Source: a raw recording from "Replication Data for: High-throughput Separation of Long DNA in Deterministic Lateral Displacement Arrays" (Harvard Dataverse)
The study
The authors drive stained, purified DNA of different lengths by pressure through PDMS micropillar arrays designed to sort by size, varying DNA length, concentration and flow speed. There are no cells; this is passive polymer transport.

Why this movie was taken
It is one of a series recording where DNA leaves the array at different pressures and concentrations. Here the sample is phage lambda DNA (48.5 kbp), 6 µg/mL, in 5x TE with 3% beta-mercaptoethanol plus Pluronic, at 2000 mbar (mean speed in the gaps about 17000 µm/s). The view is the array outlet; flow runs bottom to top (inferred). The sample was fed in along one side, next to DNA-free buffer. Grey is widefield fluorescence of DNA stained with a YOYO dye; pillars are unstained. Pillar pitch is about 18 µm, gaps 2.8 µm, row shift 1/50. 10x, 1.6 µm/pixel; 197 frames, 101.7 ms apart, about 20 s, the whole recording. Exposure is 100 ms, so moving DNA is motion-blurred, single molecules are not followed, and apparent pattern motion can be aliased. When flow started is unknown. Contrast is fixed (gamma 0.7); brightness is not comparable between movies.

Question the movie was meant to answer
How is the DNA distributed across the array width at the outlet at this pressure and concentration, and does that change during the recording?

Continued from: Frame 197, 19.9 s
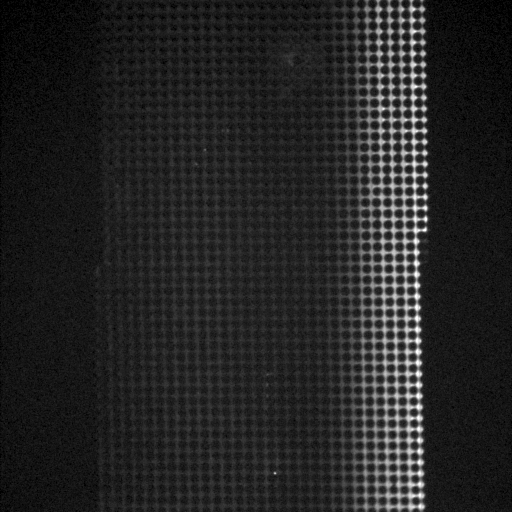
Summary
Pressure drives lambda DNA coils through rows of offset pillars, which should deflect coils above a critical size along the array's tilt. At the outlet the DNA stays on one side: from 0.0 to 19.9 s, most YOYO signal lies in about the outer quarter of the array, with a faint level elsewhere. Flow toward the outlet is confirmed by patterns reaching downstream rows later and by single bright objects crossing the field (4.2 and 15.9 to 16.1 s, at 4 to 7 mm/s). The tilt leads away from the DNA-rich wall, so this DNA was probably fed along that wall and has been displaced little. Its time-averaged inner margin runs along the channel, not along the leaning lanes, as mean-flow transport would. Within the stream, lane-to-lane sharing keeps changing. It forms a sharp-edged plateau at 3.3 s, becomes graded by 3.6 s, and has a bright inner rim at 3.8 s; sharp edges recur near 6.9, 12.6, 15.7 and 16.9 s, and wide gradients near 12.2 and 15.9 s. Sometimes lanes change in opposite directions at a constant total (12.2 to 12.5 s); at other times the whole stream gains or loses (2.2 to 2.6 s). The total varies by about 5% (standard deviation), so supply and sideways sharing probably both fluctuate. No lasting drift is visible.

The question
The movie shows DNA concentrated along one wall, typically with a five-to-six-lane core and a fringe of two or three lanes, out of about 30 lanes. The profile fluctuates, sometimes between exposures (3.3 to 3.6 s, 12.5 to 12.8 s), but the stream stays confined and shows no net trend. Slower recordings of the same array show what displacement looks like: the densest lane lies about 14 lanes from this wall at 20 mbar, about seven at 200 mbar (concentration inferred) and about six at 500 mbar, against the outermost two here. Displacement of lambda DNA at low concentration is thus largely lost at 2000 mbar, assuming the same feed side. Stretching of coils in fast flow, making them thinner in the gaps, is a plausible cause that this movie cannot show. The 100 ms exposures cannot resolve faster swings, and no single frequency stands out.

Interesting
First, the stream switches between graded and sharp-edged profiles, sometimes with a bright rim or two maxima. Most lanes of the stream vary by 7 to 13% here and by up to 17 to 18% at 200 and 500 mbar, but by only about 1 to 3% at 20 mbar, so the fluctuation depends on flow. I am confident of it, but not of the cause. Elastic waves in similar arrays were reported at 400 µg/mL, about four times overlap [PMC10893274], far above 6 µg/mL. That study attributes stripes along the flow to concentration fluctuations and focusing in the inlets, which may apply here. Fast imaging of inlet and outlet with tracer beads, and DNA-free controls, would separate these.

Second, isolated molecules in the DNA-poor lanes are caught crossing between lanes at least eight times (for example 2.0, 8.2, 8.8, 12.6 and 16.3 s): each is a dash between successive pillars, usually joined to trails in one lane upstream and the next lane toward the wall downstream. This is the zigzag step expected of undisplaced molecules. Confidence is fairly high; strobed tracking would test whether the dense stream does the same.

Third, one bright object near the opposite wall crosses the whole field along a single lane (15.9 to 16.1 s). It may be a long molecule or aggregate still displaced at this speed. Its identity is unknown; filtering the sample or sizing collected DNA would help.

